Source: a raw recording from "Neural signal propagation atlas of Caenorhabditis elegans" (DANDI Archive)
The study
The authors activate single head neurons of C. elegans, one at a time, with a cell-sized two-photon spot while imaging calcium across the head, to ask how activity propagates between neurons and how this compares with the anatomical wiring.

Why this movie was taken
It is one excerpt, not chosen for its content, from recordings of 113 wild-type-background animals, each up to 40 min. Worm 44 is an immobilized, awake L4 (AML462) with nuclear GCaMP6s (brighter = more calcium) and the light-activated actuator GUR-3/PRDX-2 in its neurons. Left: fluorescence; small spots are neuronal nuclei, much larger blobs probably not neurons. Right: dF/F against the first 7 s, orange up, blue down, saturating at ±60%, each frame averaged with the one before; movement gives paired orange and blue edges. Pulses: SIBDR, 7.5-8.0 s (ring 58% from left, 60% from top of each panel); RIAR, 38.2-38.7 s (64%, 39%). The ring appears 3 s before a pulse and is red during it; a flash only then can be laser artefact. Spinning-disk maximum projections of about 25 planes, 2 volumes/s, 0-59.01 s; depth is lost. Motion and bleaching are uncorrected; scale and orientation are not given.

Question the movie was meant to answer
Does calcium change in the targeted neuron or in others around each pulse, and if so where, when and in which direction?

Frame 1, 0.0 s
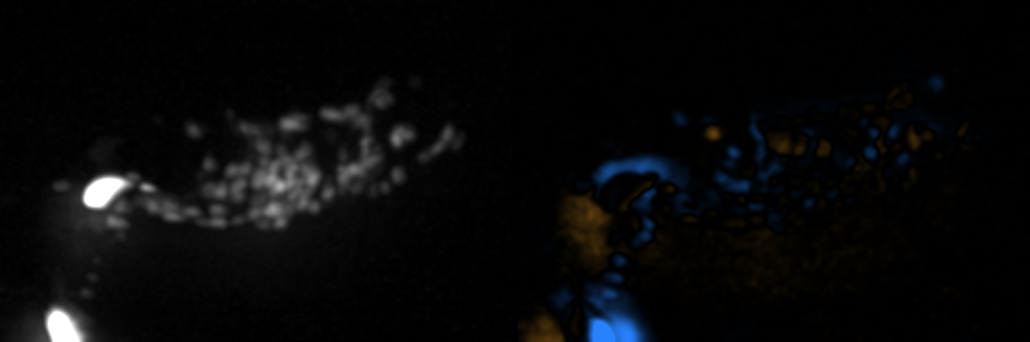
The system is the head nervous system of an awake, immobilized worm: ganglia crowded around the nerve ring, where neurons exchange signals through chemical synapses, gap junctions and diffusible neuropeptides. Many C. elegans neurons use graded potentials, so calcium entering through voltage-gated channels can rise or fall gradually with membrane voltage. Nuclear GCaMP6s follows that calcium with a lag, missing fast or purely neurite-local signals. This matters for RIAR, because RIA is known from other work to have separate calcium domains along its axon [PMC6325537]. GUR-3 with PRDX-2 lets light depolarize a chosen neuron. The experiment will drive SIBDR, a cholinergic head motor neuron [PMC4769160], then RIAR, an interneuron linked to head steering, and ask which other cells follow.

The network is now unstimulated, within the baseline window. Nuclei pack the central ganglia and thin into a chain reaching toward a very bright, much larger body, probably non-neuronal. A few nuclei sit modestly above or below their own 7-s average, and opposing changes flank the large bodies. This first image is a single depth sweep set against an average of sweeps, so the mixture mainly reflects which depths that sweep caught; it is evidence of neither spontaneous activity nor movement. A real response should fill a nucleus and persist through successive sweeps.

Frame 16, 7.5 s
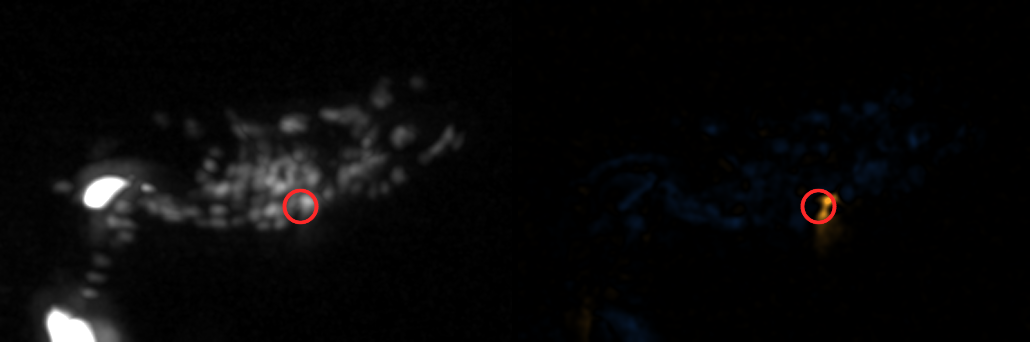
The network stayed close to rest until the pulse, and SIBDR is now being driven. After the first second, nuclei across the ganglia drifted only faintly, with no cell climbing steadily. The strong opening differences were gone by 1.0 s, once sweeps of both directions were averaged. The nuclei themselves have not moved in the plane, so those differences came from depth sampling rather than activity or displacement.

The pulse should open GUR-3-dependent cation conductance, depolarize SIBDR and let calcium in through voltage-gated channels. A compact increase does appear at the target, but it is brightest toward the edge of the ring, where a nucleus more than doubles at once, and a haze trails beyond the nuclear cluster where no nucleus is visible. So immediate and diffuse a signal is mostly laser-evoked light; only persistence afterwards would establish a calcium response in SIBDR.

No other neuron has visibly joined. The weak, widespread decrease began before stimulation, about 7% over the first 6 s, so it cannot be inhibition by SIBDR. Bleaching or slowly falling calcium could cause it.

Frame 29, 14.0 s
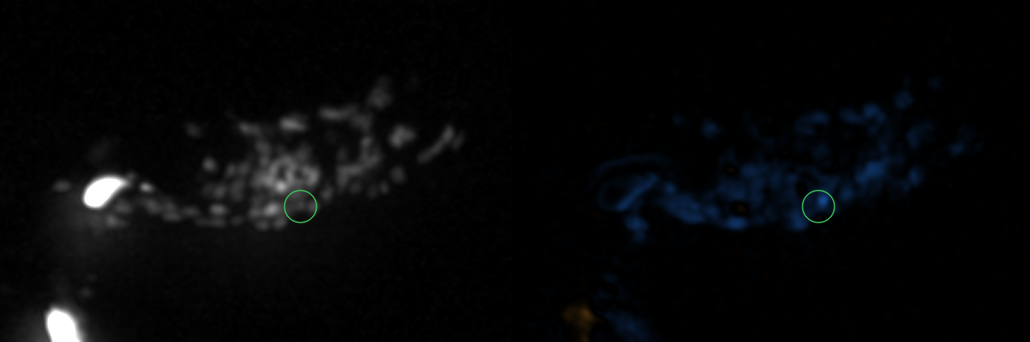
SIBDR shows no sustained calcium rise after its pulse, and no follower neuron can be identified. The haze is already gone at 8.0 s, so it was laser light. A nucleus at the centre of the target is still about 1.5 times its baseline then, and roughly 10-20% above it in most sweeps to 11.0 s. That is a candidate calcium transient, but the excess after 8.5 s is no larger than chance fluctuations of nuclei elsewhere.

What clearly lasts is a loss in the immediately adjoining nucleus, where the pulse was brightest. It falls by about a third to a half relative to other nuclei by 8.5-9.0 s, in sweeps of both directions, and stays there to 14.0 s. Because it appears at once under the laser and the nuclei stay in place, local bleaching of GCaMP6s is probable; calcium dropping in SIBDR or a neighbour is possible.

The apparent collective dimming from 12.0 to 14.0 s comes largely from dim alternate depth sweeps. The sweeps between them fall smoothly, to about 88% of baseline, continuing the decline that preceded the pulse. That argues against network-wide inhibition triggered by SIBDR.

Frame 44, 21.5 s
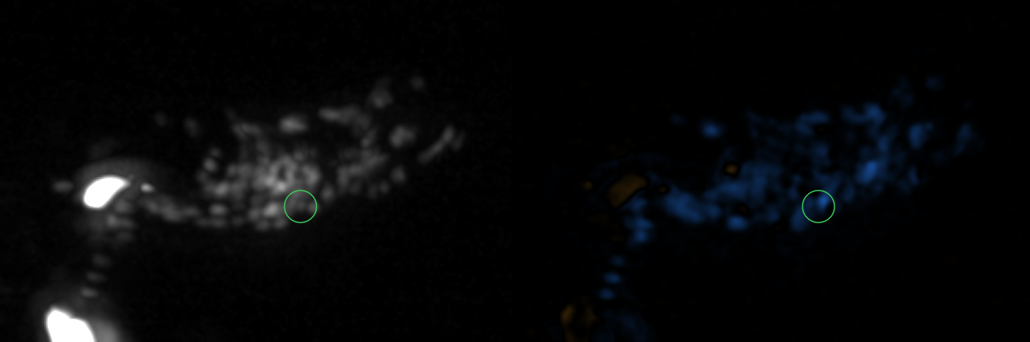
SIBDR still shows no calcium rise, and no other neuron brightens lastingly 14 s after its pulse. The loss beside the target persists at about six to seven tenths of the level expected from other nuclei, neither recovering nor spreading.

The broader dimming seems to ease by 16.5 s and deepen again by 21.5 s, but the easing is confined to alternate depth sweeps, which had been unusually dim at 14-15 s and then recovered. The sweeps between them continue a gradual decline to about 80% of baseline. The neurons therefore give no sign of a brain-wide recovery and relapse, and the nuclei hold their positions within the plane.

The nuclear group beyond SIBDR, away from the bright body, is fading fastest: its brightest nucleus is down to about half its baseline by 21.5 s. It has fallen smoothly since the first seconds, before SIBDR was driven, so a slow calcium decrease in those neurons is possible but is not a response to the pulse. Brief small increases at the cluster's edge show no lasting rise.

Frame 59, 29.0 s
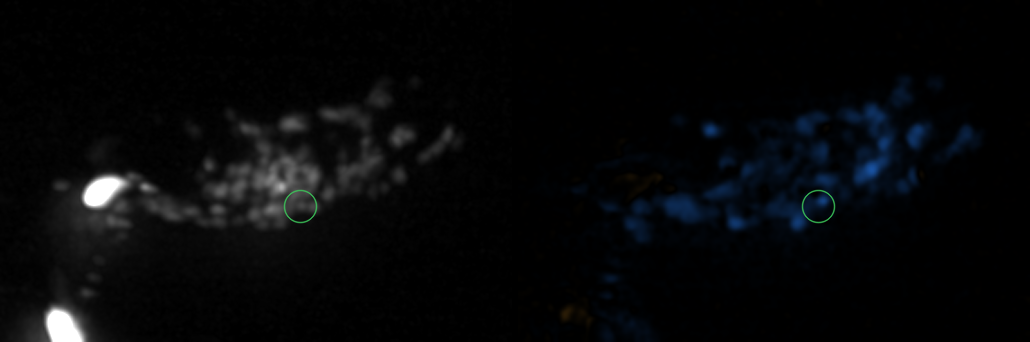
The head network stays quiet, with no neuron showing a sustained calcium rise by 29.0 s, more than 20 s after SIBDR was pulsed. A delayed excitatory response, for example through slow peptide signalling, is therefore not apparent, although nuclear GCaMP6s could miss a weak or neurite-confined one.

The decrease at the target remains compact even at 25.0 s, when dimming around it is lighter. That favours a lasting local loss, probably laser bleaching, over a brief calcium undershoot. A neighbouring nucleus just outside the target has also faded faster than most, but gradually rather than in a step at the pulse.

The group beyond SIBDR is still the strongest decrease and continues its smooth fall, to about half of baseline, while the flicker elsewhere comes from uneven alternate depth sweeps. One or more tonically active neurons there may be settling to lower calcium. Their nuclei have not shifted within the plane, though slow movement in depth remains possible, and one pulse cannot establish inhibition.

RIAR will thus be stimulated from an already dimmed network, so its response must be judged against the preceding seconds rather than zero.

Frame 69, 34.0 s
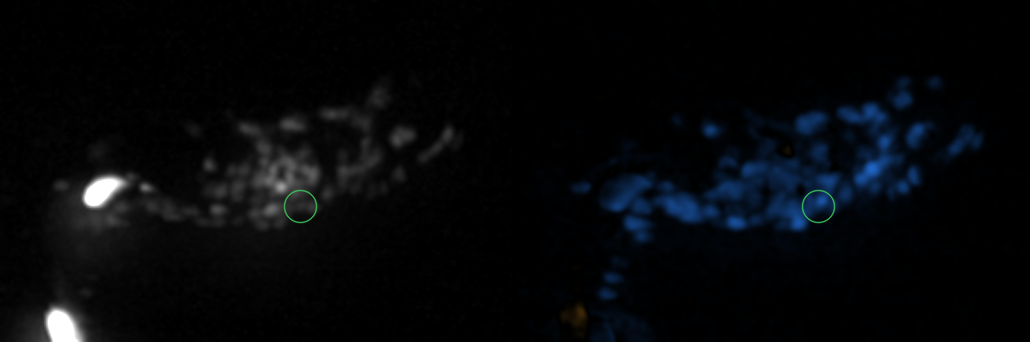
The network gives no sign of a new calcium response in this interval: no nucleus brightens and holds, and the target of the first pulse stays low. SIBDR has therefore shown no detectable late excitation of itself or of a partner for more than 25 s.

The dimming of the ganglia appears lighter around 30.0-30.5 s and 33.0 s and deepest at 34.0 s, when the chain of nuclei and the edge of the large, probably non-neuronal body also fall. These swings belong to one depth-sweep direction: at 34.0 s that sweep is about a fifth dimmer than the sweeps half a second before and after it, which agree with each other at nearly three quarters of baseline. The underlying neuronal signal is therefore declining slowly and smoothly, with no second-scale inhibitory state.

Beneath that flicker, the group beyond SIBDR has fallen to about two fifths of its starting brightness, and one nucleus on the cluster's edge toward the bright body also remains lower than its neighbours. Such unequal fading suggests lower calcium in particular neurons or slow drift in depth as well as bleaching; neither decrease began with the pulse.

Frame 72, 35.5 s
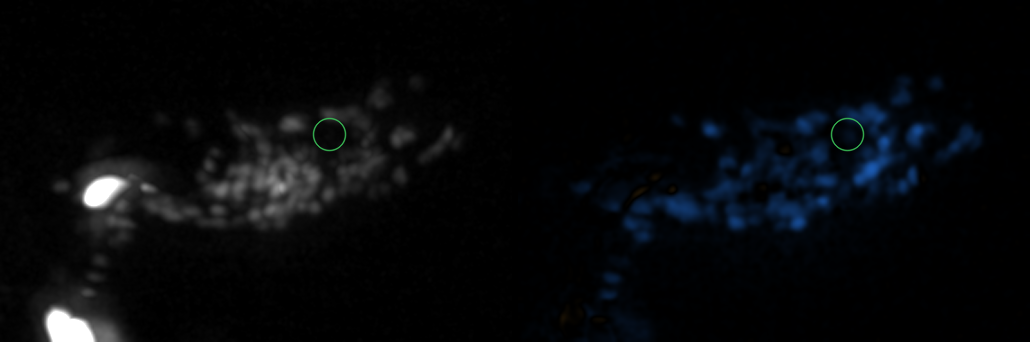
The network is still at rest before RIAR is stimulated, and no neuron starts a sustained calcium rise. The deep dimming at 34.0 s has eased across most ganglia by 35.0 s, while the edge of the bright, probably non-neuronal body swings from below baseline to slightly above it and a small spot beside it turns positive. This reversal is the end of one dim depth sweep: the sweeps on either side had not changed and the nuclei have not moved in the plane. It reports neither a calcium recovery nor a head movement.

The group beyond SIBDR stays lowest and the first target stays below baseline, so these local losses outlast the shared fluctuation.

RIAR's target is now marked, but it lies over a dim gap with no distinct nucleus. RIAR may hold little calcium or indicator, or sit slightly off the mark. A real response should therefore appear as a nucleus brightening there and outlasting the pulse.

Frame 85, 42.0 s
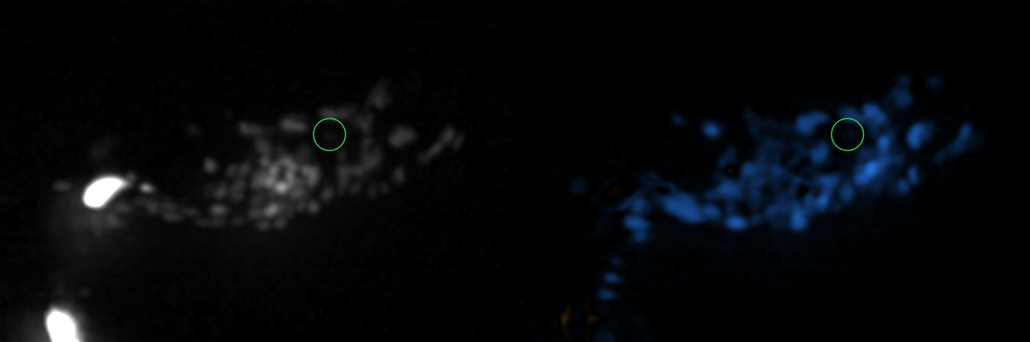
RIAR's pulse leaves no detectable calcium rise: no nucleus brightens at the target from 39.0 to 42.0 s. During the pulse a very faint glow fills the target in the images labelled 38.0 and 38.5 s and is gone at 39.0 s. That timing is what laser-evoked light would produce, and the weak signal shows how little indicator lies there. Light through GUR-3 should have depolarized RIAR, but the nucleus may have been missed or too dim to register, or calcium may have stayed in RIA's axonal compartments, which are known from other work [PMC6325537] and which a nuclear indicator would not report.

One possible follower, a small spot in the central ganglia, is weakly positive at 39.0 s and fading by 40.0 s. It was already positive before and during the pulse and is a nucleus that has dimmed less than its neighbours, so it is not evidence of input from RIAR.

By 42.0 s dimming deepens across the ganglia, but only in one depth-sweep direction, as it did before the pulse. That argues against inhibition by RIAR. The group beyond SIBDR remains lowest, continuing the decline it showed before this pulse.

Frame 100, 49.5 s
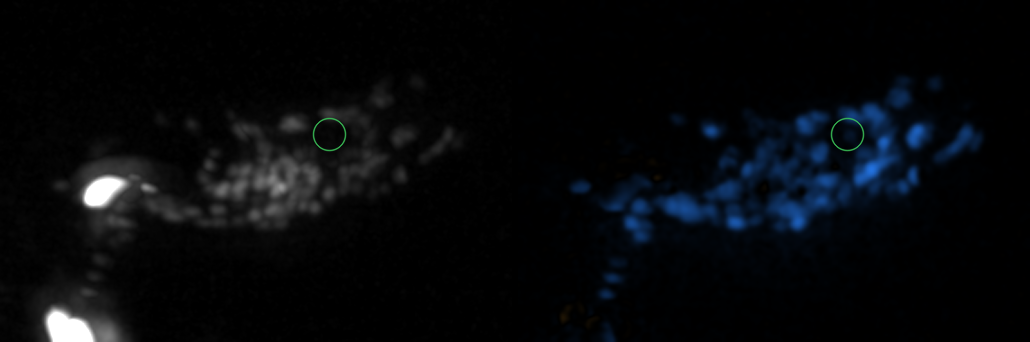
RIAR still shows no detectable calcium rise nearly 11 s after its pulse, and no partner brightens and holds. The nearest thing to a delayed response is a central nucleus that turns weakly positive at 44.5 s, falls back toward baseline by 47.0 s and stays less dimmed than its neighbours to 49.5 s. Slow recruitment by RIAR would make it rise in every depth sweep, but it jumps only in one sweep direction and stays level in the other.

The rearrangement of decreases across the central ganglia between 43.0 and 44.5 s has the same source. Two unusually dim sweeps in that direction, at 42.0 and 43.0 s, are followed by ordinary ones, while the sweeps between them hardly change. The nuclei hold their positions to well within their own width, so the worm's head did not visibly move.

Tissue beside the bright body brightens, weakens and brightens again, out of step with the neurons, so it offers no evidence of signalling. The group beyond SIBDR stays lowest, now near a third of its starting level, with no step caused by RIAR's pulse.

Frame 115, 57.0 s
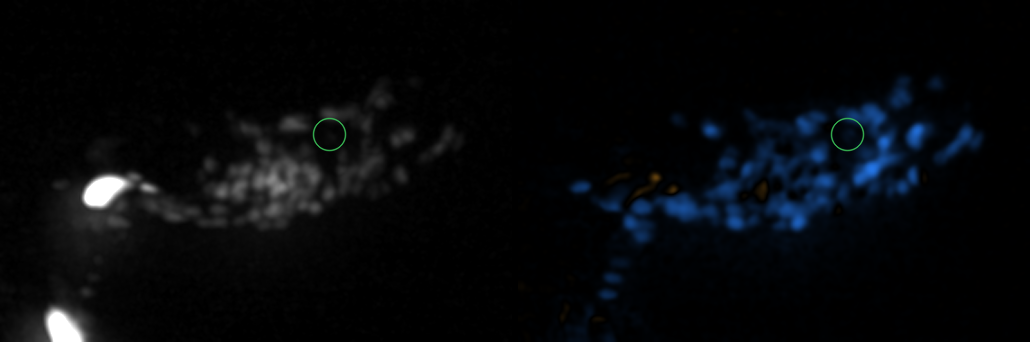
RIAR has recruited no neuron into a lasting calcium rise by 57.0 s, about 18 s after its pulse, and no nucleus has brightened at its target. A slow follower, as peptide signalling might produce, is therefore not apparent.

The best remaining candidate is a central nucleus that turns faintly positive at 53.0 s, is no longer positive at 54.5 and 56.0 s, and returns more clearly at 57.0 s. Calcium in one neuron would change the nucleus in successive sweeps, yet it is raised only in sweeps of one direction and stays at or below baseline in those between at 52.5 and 56.5 s. Uneven depth sampling, which also makes the surrounding dimming patchier at 53.0 and 57.0 s, is therefore the likely cause, and neither appearance is timed to RIAR.

Tissue beside the bright body brightens around 54.5-56.0 s, then shrinks to thin streaks and small spots by 57.0 s. This edge-like change in a very bright neighbour is not neuronal recruitment.

Most ganglia stay dim, and the group beyond SIBDR remains lowest, so neither pulse visibly reset the network.

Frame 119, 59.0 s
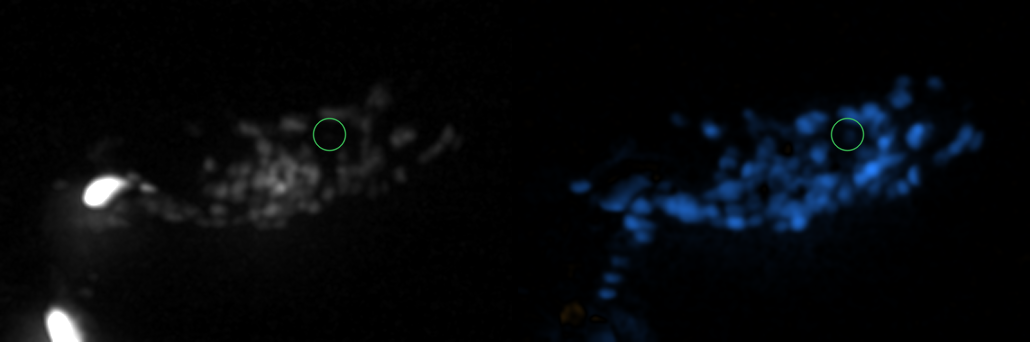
The network ends the recording with no neuron held in a raised-calcium state, and the last candidate follower is not supported as a calcium event. The central nucleus stays positive through 57.5 s, then falls to about baseline by 58.0 s, as the positive streaks beside the bright, probably non-neuronal body vanish. Both changes arrive with a single dim depth sweep, while the nuclei stay in place, so neither neural activity nor a head movement is needed.

Through 59.0 s most nuclei are left at roughly half to two thirds of their starting brightness, and the group beyond SIBDR at about a quarter, while a few central nuclei keep nearly nine tenths. Bleaching probably contributes, but uniform bleaching of one indicator would not readily fade neighbouring groups so unequally; falling calcium or slow drift in depth may add to it. RIAR's target still has no brightened nucleus 20 s after its pulse.

Neither pulse therefore produced an identifiable lasting response. The brief increase at SIBDR's target remains ambiguous between calcium and laser light. With one trial each and no confirmed activation of either neuron, this does not show that their connections are silent.

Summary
The worm's head ganglia exchange signals through chemical synapses, gap junctions and peptides. Membrane depolarization admits calcium, which nuclear GCaMP6s reports slowly; GUR-3/PRDX-2 should let light depolarize one chosen neuron. The network stayed near baseline until SIBDR was pulsed at 7.5 s. An immediate flash appeared at its target, with haze beyond the nuclei that had gone by 8.0 s. A nucleus at the target's centre was then still about 1.5 times baseline and had faded by about 11 s; the adjoining nucleus, where the flash was brightest, kept a lasting loss. Most ganglia dimmed gradually from the first seconds, before either pulse, to roughly half to two thirds by 59.0 s. The apparent easing and deepening (16.5-20, 34.0, 42-44.5, 58.0 s) belongs to alternate depth sweeps; the nuclei themselves stayed in place in the plane. RIAR's pulse at 38.2-38.7 s gave only a very faint glow that ended with it. Brief increases in a central nucleus at 44.5, 53.0 and 57.0 s occurred in one sweep direction only, so they are not recruitment. The network ended with no sustained calcium rise.

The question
Partly. In SIBDR, calcium may have risen briefly: a nucleus at the target stayed bright at 8.0 s after the haze had gone, and slightly raised to about 11 s, but the later excess is within the range of chance fluctuations and laser light could explain the start. The abrupt loss in the adjoining nucleus is the one clear change tied to a pulse, and is probably bleaching. RIAR shows no lasting rise; only a faint flash during the pulse. No other resolved nucleus shows a step after either pulse that stands clearly above fluctuations at unstimulated times. The same comparison readily shows lasting rises at the targets in another worm of this dataset (RIH and an unidentified neuron), and a target IL1VR also rises clearly in a third, so a response of that size would not have been missed in a resolved nucleus. The widespread decrease began before SIBDR's pulse and did not change with either, so it is not inhibition by them. Neither activation is confirmed, and each neuron was pulsed once, so the movie cannot show whether their connections are functional or silent.

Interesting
1. The nuclear group beyond SIBDR, away from the bright body, falls smoothly from the first seconds to about a quarter of its starting brightness, through both pulses. Tonically active neurons there may have settled to lower calcium. The fall is clear, its cause is not: faster bleaching or drift in depth could add to it. Track these nuclei in three dimensions with a calcium-insensitive red marker, with and without pulses.

2. The compact loss beside SIBDR's target appears within a second of the pulse and lasts. Local GCaMP6s bleaching is probable, lowered calcium in SIBDR or a neighbour possible. Repeat the pulse in animals lacking GUR-3; persistence would favour bleaching.

3. The dimming of the whole network is unusual. In five other worms filmed this way the median nucleus ended the minute at 82-103% of its start, against about 55% here, and this clip begins some 29 min into its recording, so bleaching at this rate cannot have run throughout. A few central nuclei kept nearly nine tenths while others lost three quarters. A slow shift to lower calcium across many neurons, perhaps neuromodulatory, is one guess; depth drift or brighter illumination are others. Compare the red marker over the same minute, and test peptide involvement in unc-31 mutants.

